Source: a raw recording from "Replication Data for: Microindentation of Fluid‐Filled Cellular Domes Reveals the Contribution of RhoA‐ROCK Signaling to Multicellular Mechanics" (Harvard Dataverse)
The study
The authors use cultured cell monolayers that form fluid-filled domes (places where the sheet lifts off the dish), indent them with a micro-tensiometer, and test the role of RhoA-ROCK signalling in multicellular mechanics.

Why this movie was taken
It belongs to a confocal permeability assay with 4 kDa dextran, in which nine fields were each recorded twice at '0hr' and twice at '2hr' of Rho activator (Rho Activator II, inferred; dose unknown). There is no untreated time-matched control. This is field 9, last of its four recordings, begun 183 min after the first baseline began, with higher detector gain and possibly changed focus. Live cells, top view; cell type is not stated (iPSC-derived choroid-plexus-like epithelium inferred). Grey is 488 nm-excited fluorescence, inferred to be dextran; darker areas then have less dye in the optical section. There is no recorded cell label, domes are not annotated, and the bright specks are unidentified. One confocal plane, 4x/0.2 NA, 3.04 µm per pixel (field 3.1 mm wide), binned 2x2; 15 frames, 86 s apart, 0 to 1198 s. A second plane 30 µm away is omitted. Contrast is fixed within the movie, with the brightest specks clipped, but set per movie, so brightness cannot be compared between movies. Dextran and drug addition times are not recorded; no stimulus is recorded during the movie.

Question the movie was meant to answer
Does the distribution of dextran fluorescence across the monolayer and its domes change over 20 min at nominal 2 h of Rho activator, and if so where?

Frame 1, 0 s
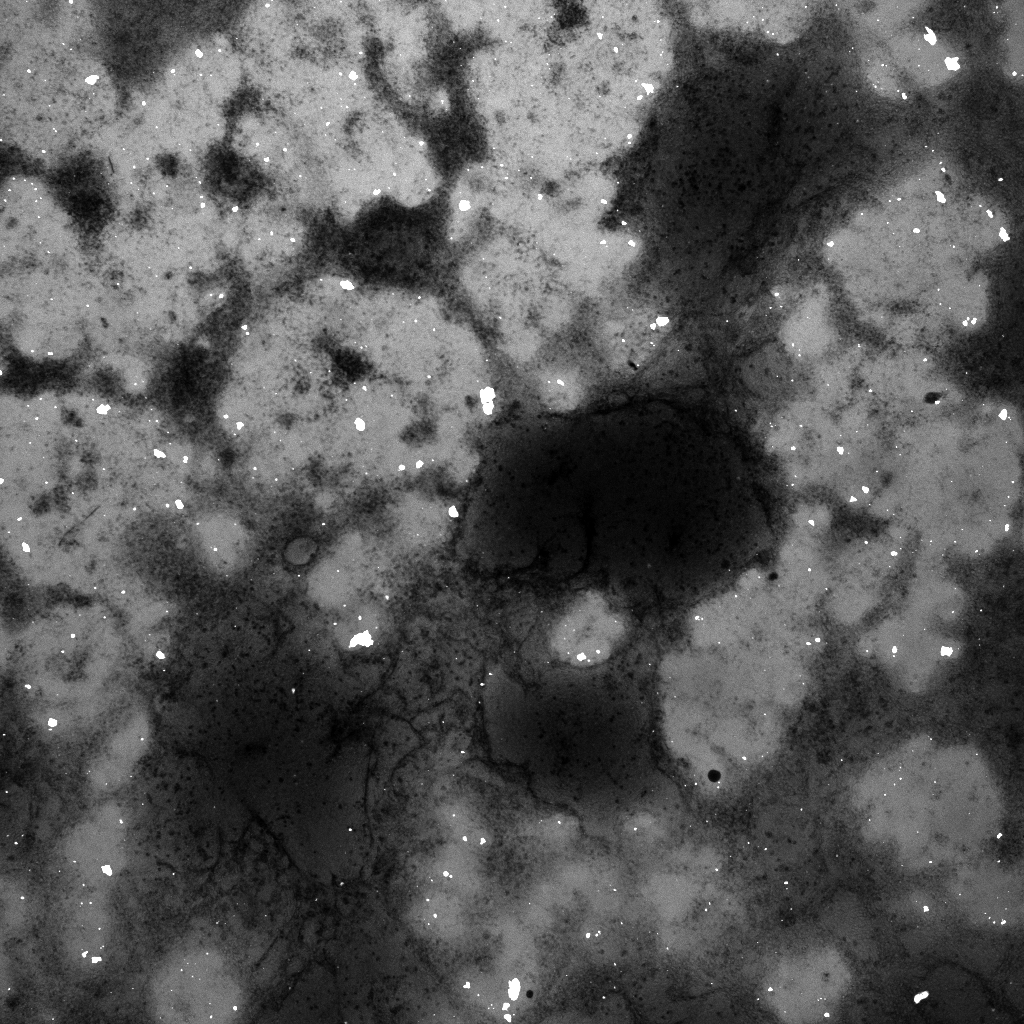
An epithelial sheet, probably choroid-plexus-like, separates the medium from the fluid beneath it. In dome-forming epithelia generally, cells pump ions toward their basal side, water follows, and the trapped fluid lifts poorly anchored patches off the dish. Tight junctions hold that fluid in and slow the passage of 4 kDa dextran. Active RhoA, through ROCK, raises myosin II contractility, which can tense the sheet and, in gut epithelium, loosen junctions [PMC7278945]. The experiment asks whether dye crosses into protected spaces after nominally two hours of activation.

The dye is already very uneven. Lobed, dye-rich areas border dye-poor ones, and several dye-poor areas, including a central one about 0.95 mm across, darken smoothly inward. That gradient would fit raised domes whose cells and fluid displace dextran, so the barrier may still be holding there. Fine dark branching lines along their margins are probably folds or crowded cells where the sheet bends. The narrower dark gaps among the lobes could instead be thick cell ridges.

Because sheet height relative to this single plane also sets brightness, and we don't know which side of the sheet the bright pools occupy, one frame cannot separate exclusion from topography or show leakage. It is the starting point for seeing whether the dark compartments fill.

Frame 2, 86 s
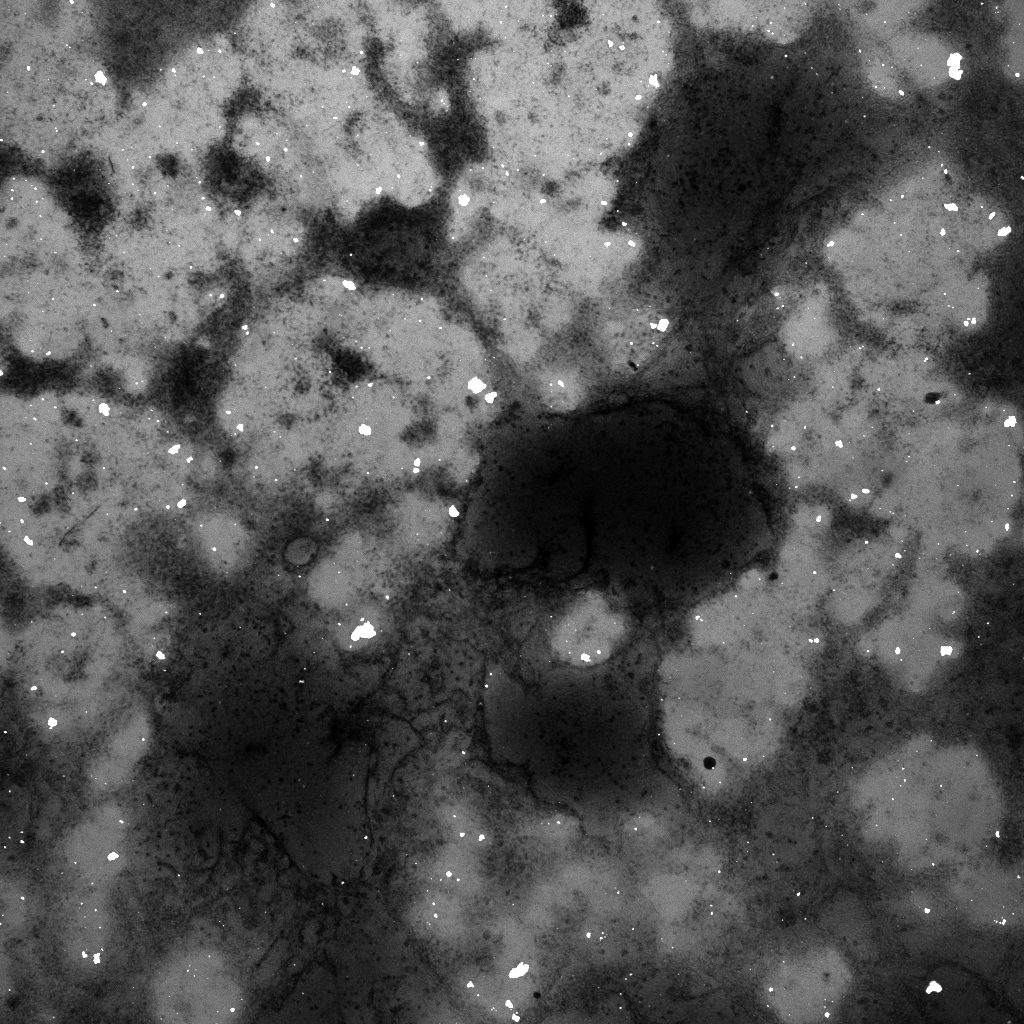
The epithelium holds its shape and its dye compartments over this first interval. The large central dye-poor region and its smaller neighbour stay equally dark, and the fold-like lines along their margins keep their course, so neither contraction nor dome collapse is visible. In free water, 4 kDa dextran should spread very roughly 200 µm in 86 s, so an open route into a dye-poor fluid space would probably begin to show. Steady borders therefore fit an intact barrier, but also a pattern set by sheet height that is already at equilibrium.

What moves is loose material. Many bright particles shift by tens of micrometres, one pair separates, and a round dark body in a dye-rich pool moves about 40 µm, while others stay put. These are probably aggregates or shed cells drifting in fluid. Larger particles lie mostly in dye-rich pools, as expected if these are low-lying pockets of medium beside raised domes, though that remains a guess.

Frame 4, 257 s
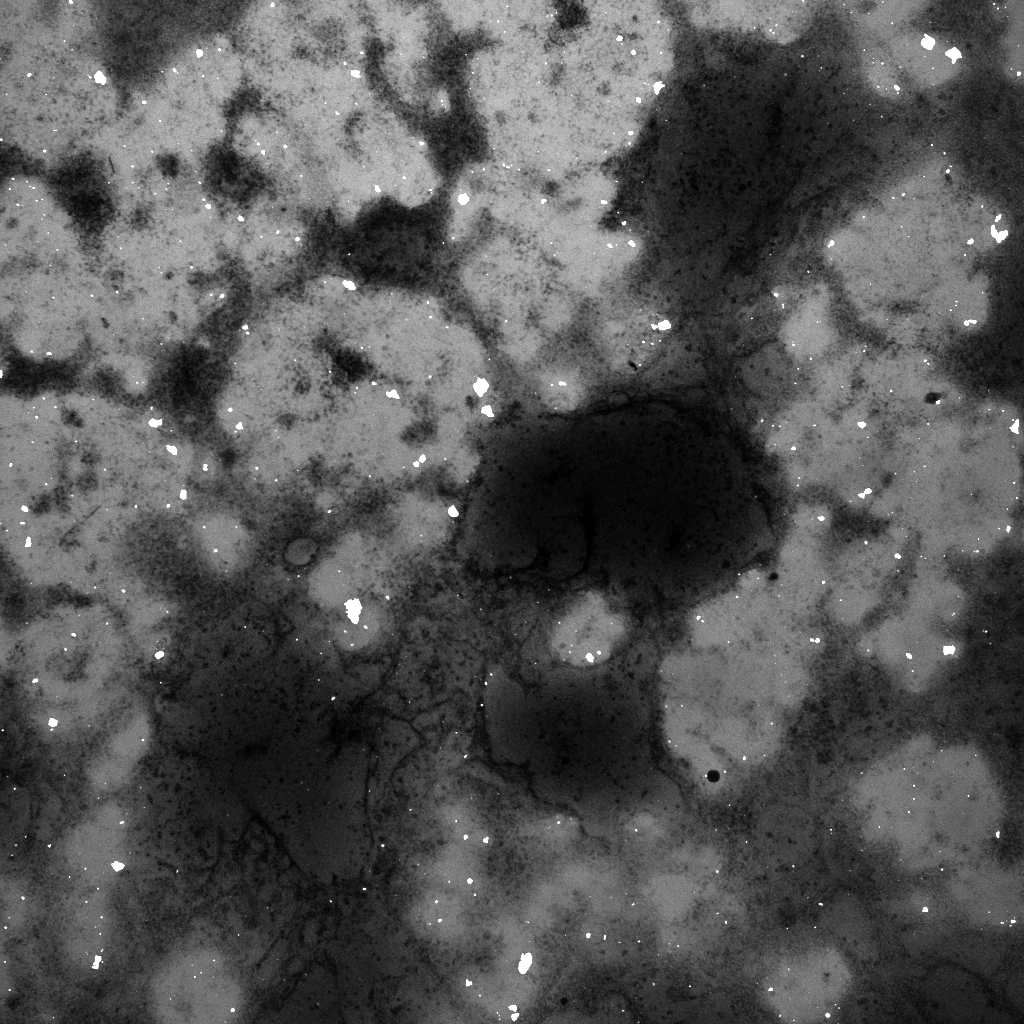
The epithelium still keeps its dye-rich and dye-poor compartments separate. By 257 s the central dye-poor region and its smaller neighbour have neither filled nor changed outline, and their fold-like margins keep their course. Only the heart of the broad dim area beside them is slightly brighter, by about 5% relative to the lobes. That could be a little dye entering or the sheet settling slightly, and one such step is too small to choose between them.

Fluid in the pools is clearly moving. One large aggregate travels about 165 µm from its pool into the adjoining lobe within 86 s, then comes roughly 100 µm back, so those two lobes are connected. Brownian motion is far too slow for a body this size, so bulk flow probably carries it, from convection, stage motion or possibly cilia. Near the field's edge, two clumps that had come into contact part again, to about 85 µm. The round dark body returns about 45 µm to where it began, at its pool's narrow end, and stays. Stirring should even out dye within each pool, so the lasting borders probably mark tissue relief or barriers, not unmixed dextran.

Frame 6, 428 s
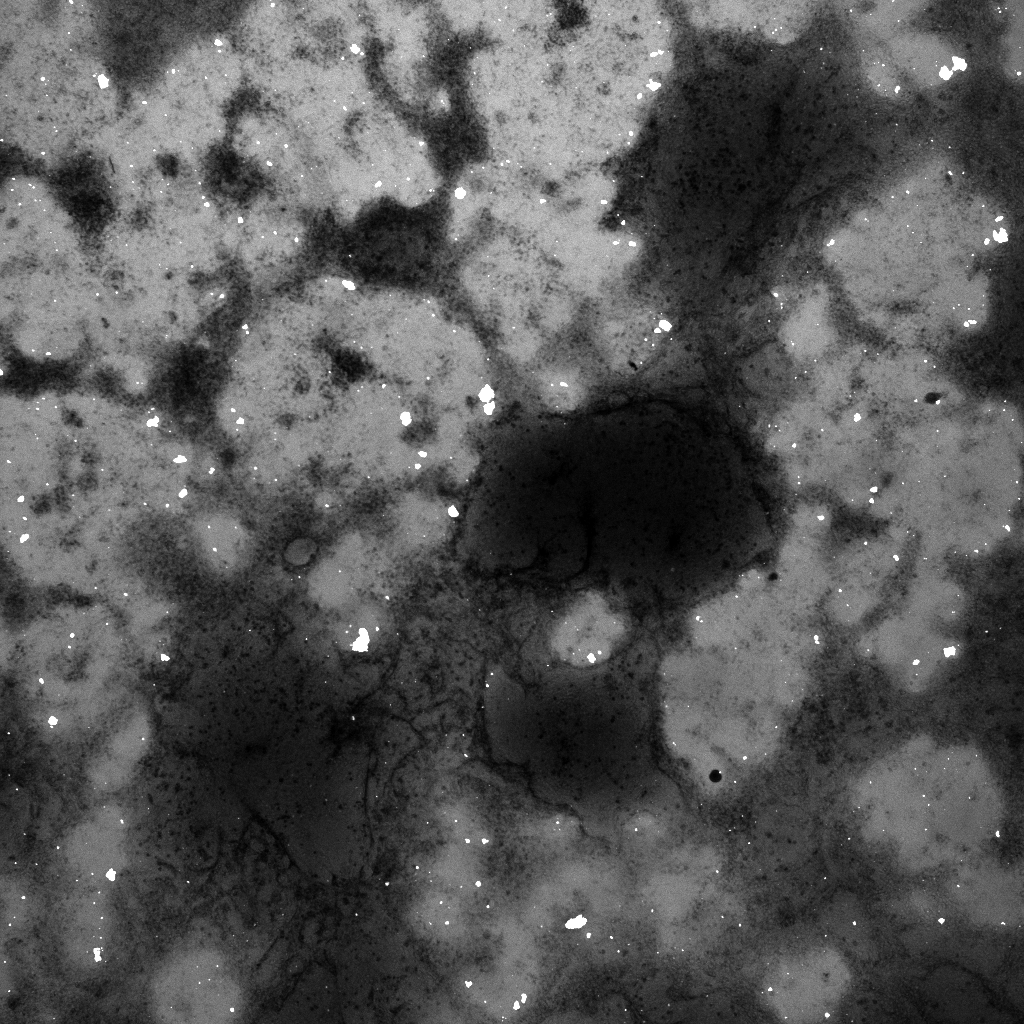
The epithelium is holding its relief in outline, but dye brightness inside its dye-poor regions has begun to creep up. By 428 s the heart of the broad dim area is about 8% brighter relative to the lobes than at the start, and the central region about 4%; the smaller neighbour has gained only 1%. The fold-like lines keep their course, so the sheet has not contracted sideways or collapsed. Slow dye entry would do this, and so would domes sinking slightly and letting more dyed medium into the optical section. A patch of dim tissue beside the broad area darkens by about 4% over the same time, which hints that sheet height is shifting there.

Fluid carries loose aggregates along different local paths. One large clump moves about 60 µm, then 35 µm, to the end of its small pool, slowing as if it were settling or meeting the tissue rim. Another, which had been shuttling back and forth near the field's edge, leaves it, travelling roughly 80 µm, then veering and covering 135 µm between soft-edged dye-rich patches, so no wall blocks that route. A joined pair also swivels around itself. Because the folds and several probably stuck particles stay put, simple stage drift cannot explain this; convection or cilia remain possible, though neither is visible. The round dark body has almost stopped.

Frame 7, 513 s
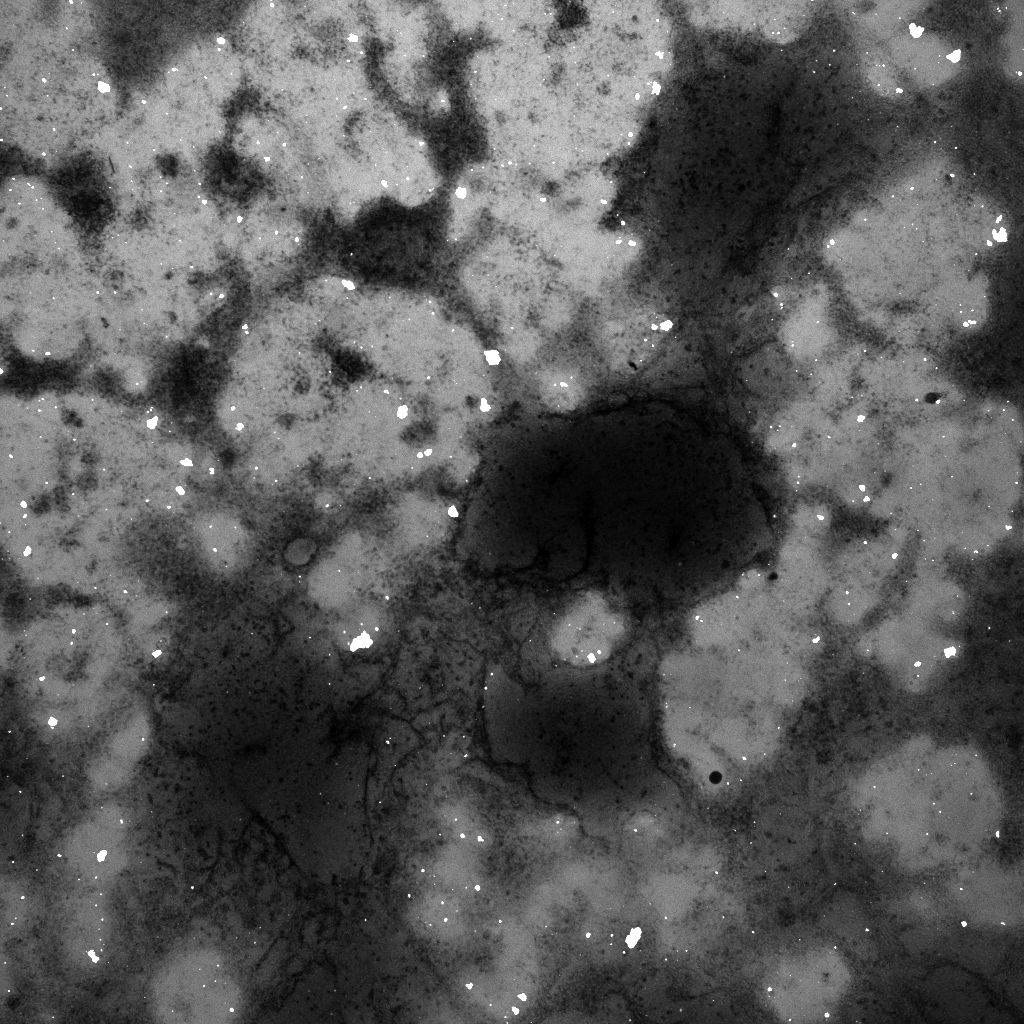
The epithelium keeps its dye borders in place while its dye-poor regions go on brightening slowly. At 513 s the broad dim area is about 10% brighter relative to the lobes than at the start, the central region 5% and the smaller neighbour 2%, with no change in outline or in the fold-like lines. In free water, 4 kDa dextran could by now spread very roughly 500 µm, enough to reach the central region's middle. A gain this small therefore argues against a large new opening from a dye-rich pool, but fits a slow leak or a slow fall in sheet height.

The fluid keeps stirring loose aggregates. The large clump leaving the field's edge speeds up, covering about 180 µm after 80 and 135 µm in the two earlier intervals, so local flow is strengthening or it has entered a faster path. Two touching pairs come apart, one beside the central region and one near the field's edge, with a member of each carried roughly 115 to 155 µm. They were probably only weakly stuck, or merely adjacent, and flow differs over short distances. The round dark body rests at its pool's end.

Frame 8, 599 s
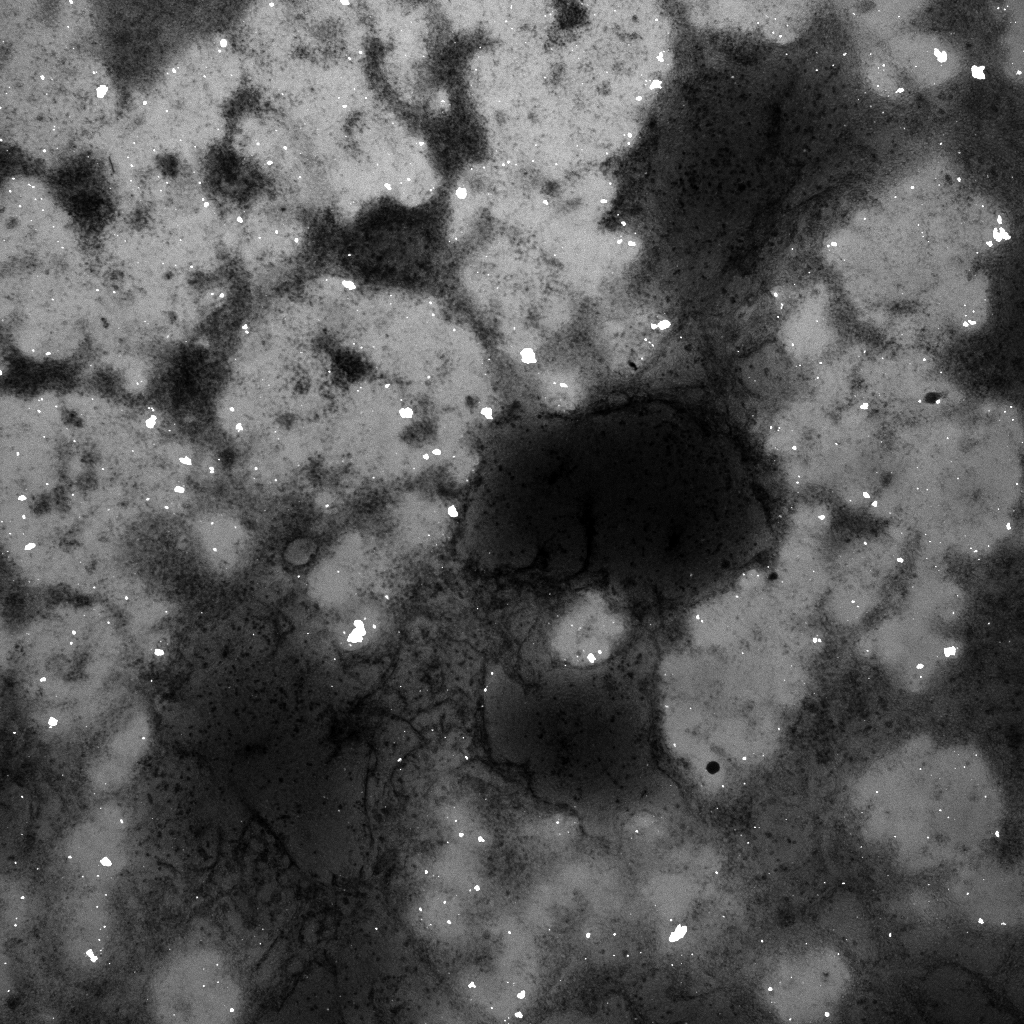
The epithelium still keeps its dye compartments: at 599 s the central dye-poor region, its smaller neighbour and their fold-like margins hold their outlines, and no contraction shows. Their insides remain slightly brighter than at the start relative to the lobes, by about 5% and 2.5%, and the broad dim area by 11%. This interval adds almost nothing, so whatever is raising them, dye entry or a sinking sheet, is slow.

Fluid above or between the cells keeps carrying loose aggregates, but the flow varies locally. The fast clump slows to about 135 µm in this interval, while the one beside the central region moves another 105 µm. Near the field's edge, two neighbours travel together for roughly 90 to 110 µm, and one passes from a dye-rich lobe over a dim border. That border therefore does not wall off aggregates at their height; the tissue there may lie lower, with fluid passing over it.

The round dark body moves about 30 µm back from its pool's end, so it is not firmly stuck there. The clump in the small pool also swivels and backs off by about 30 µm. Weak recirculation within pools probably explains both, while its driver remains unknown.

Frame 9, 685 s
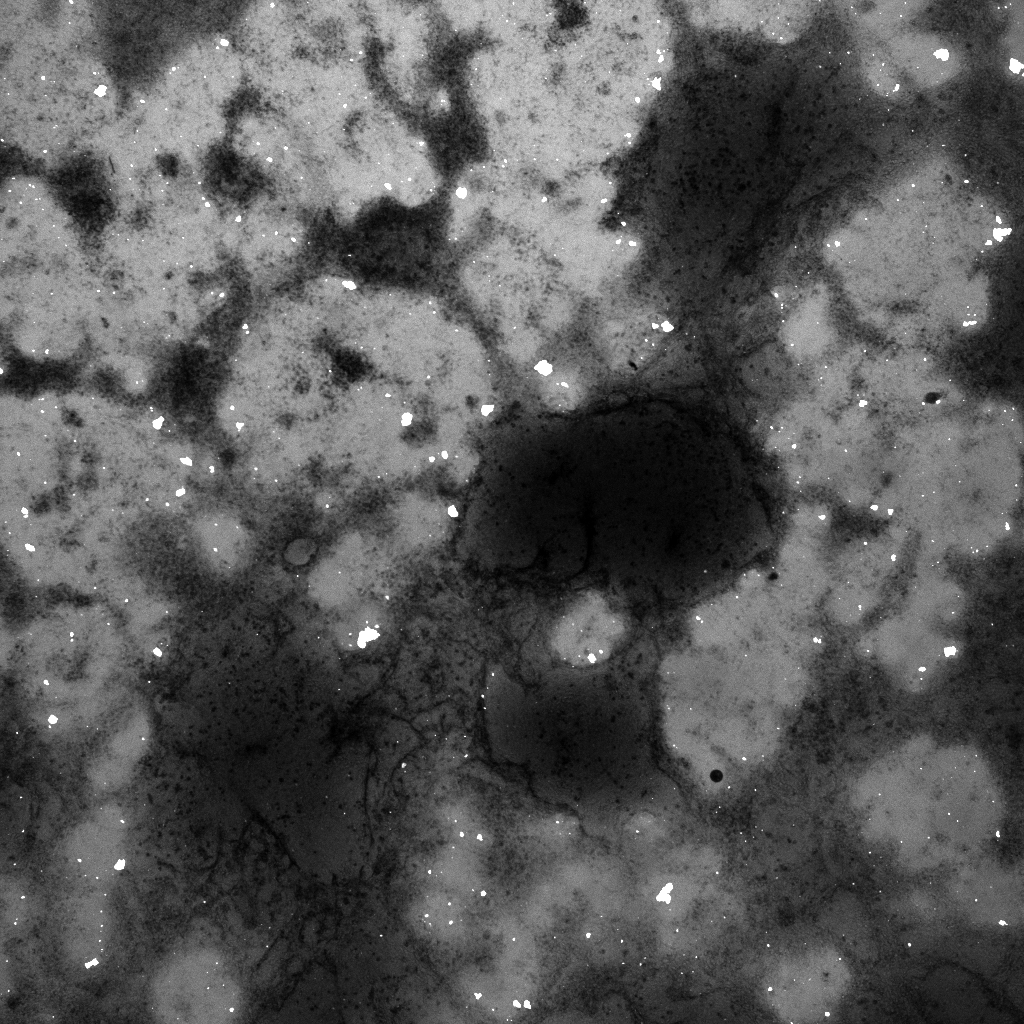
The epithelium shows no contraction: at 685 s the central dye-poor region, its smaller neighbour and their fold-like margins keep their shape. Inside, however, the slow brightening resumes. Relative to the lobes the central region is now about 8% above its start, the broad dim area 13% and the smaller neighbour 4%. The gain is uneven between regions, as expected if each has its own leak rate or its own slowly changing height, and this plane cannot tell those apart.

Flow over the tissue remains patchy. Of the two aggregates that had travelled together near the field's edge, one moves on by about 115 µm over dim tissue while the other almost stops, perhaps caught on the cells or in slack fluid. The fast clump covers roughly 125 µm, about its last pace, but the one beside the central region slows to about 60 µm as it nears a small dye-rich pocket.

The round dark body reverses again, moving about 25 µm back toward its pool's end, and the small-pool clump swivels and shifts about 35 µm. These reversals suggest unsteady local flow rather than a constant circulation.

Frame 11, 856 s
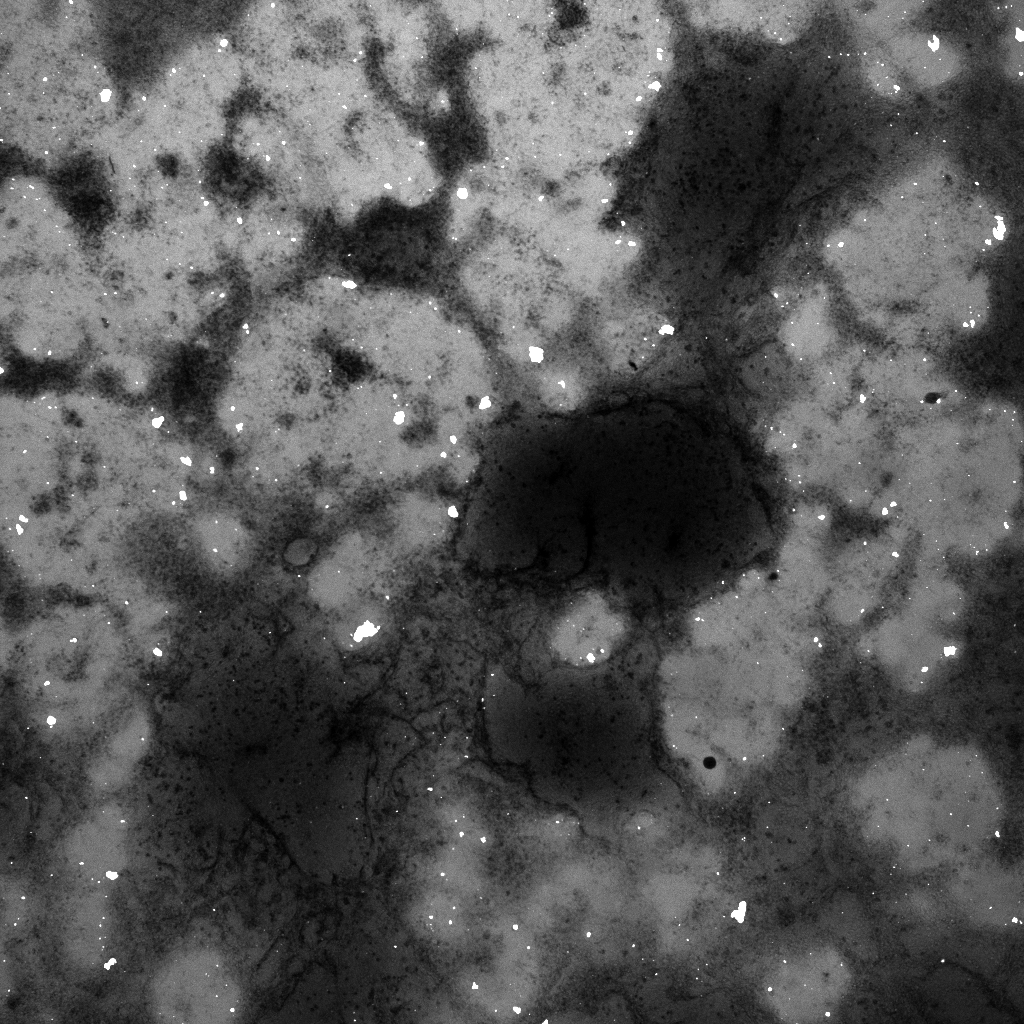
The epithelium keeps its dye compartments apart in outline. At 856 s the central dye-poor region, its smaller neighbour and their fold-like margins show no contraction or collapse. The broad dim area has crept up to about 15% above its starting brightness relative to the lobes, while the central region holds near 8% and the smaller neighbour near 2%. Meanwhile the dim tissue next to the broad area is about 7% darker than at the start. Dye entering a dome would not darken its neighbour, so part of this is probably a slow change in sheet height, with slow leakage still possible elsewhere.

Fluid flow near the tissue is becoming more uneven in time. The large clump among the soft-edged dye-rich patches covers about 70 µm, turns, then covers about 205 µm in the next 86 s and passes out over dimmer tissue. In the small pool, the other clump swivels about 90 µm up the pool, then returns roughly 75 µm. An aggregate above the central region similarly backs away from the dye-rich pocket by about 75 µm, then regains 40 µm. The round dark body barely moves, then backs off about 35 µm from its pool's end. Brief pulses of convection or mechanical disturbance could push fluid this way; cilia are also possible, but none are visible. The folds stay put, so the tissue itself is not being displaced sideways.

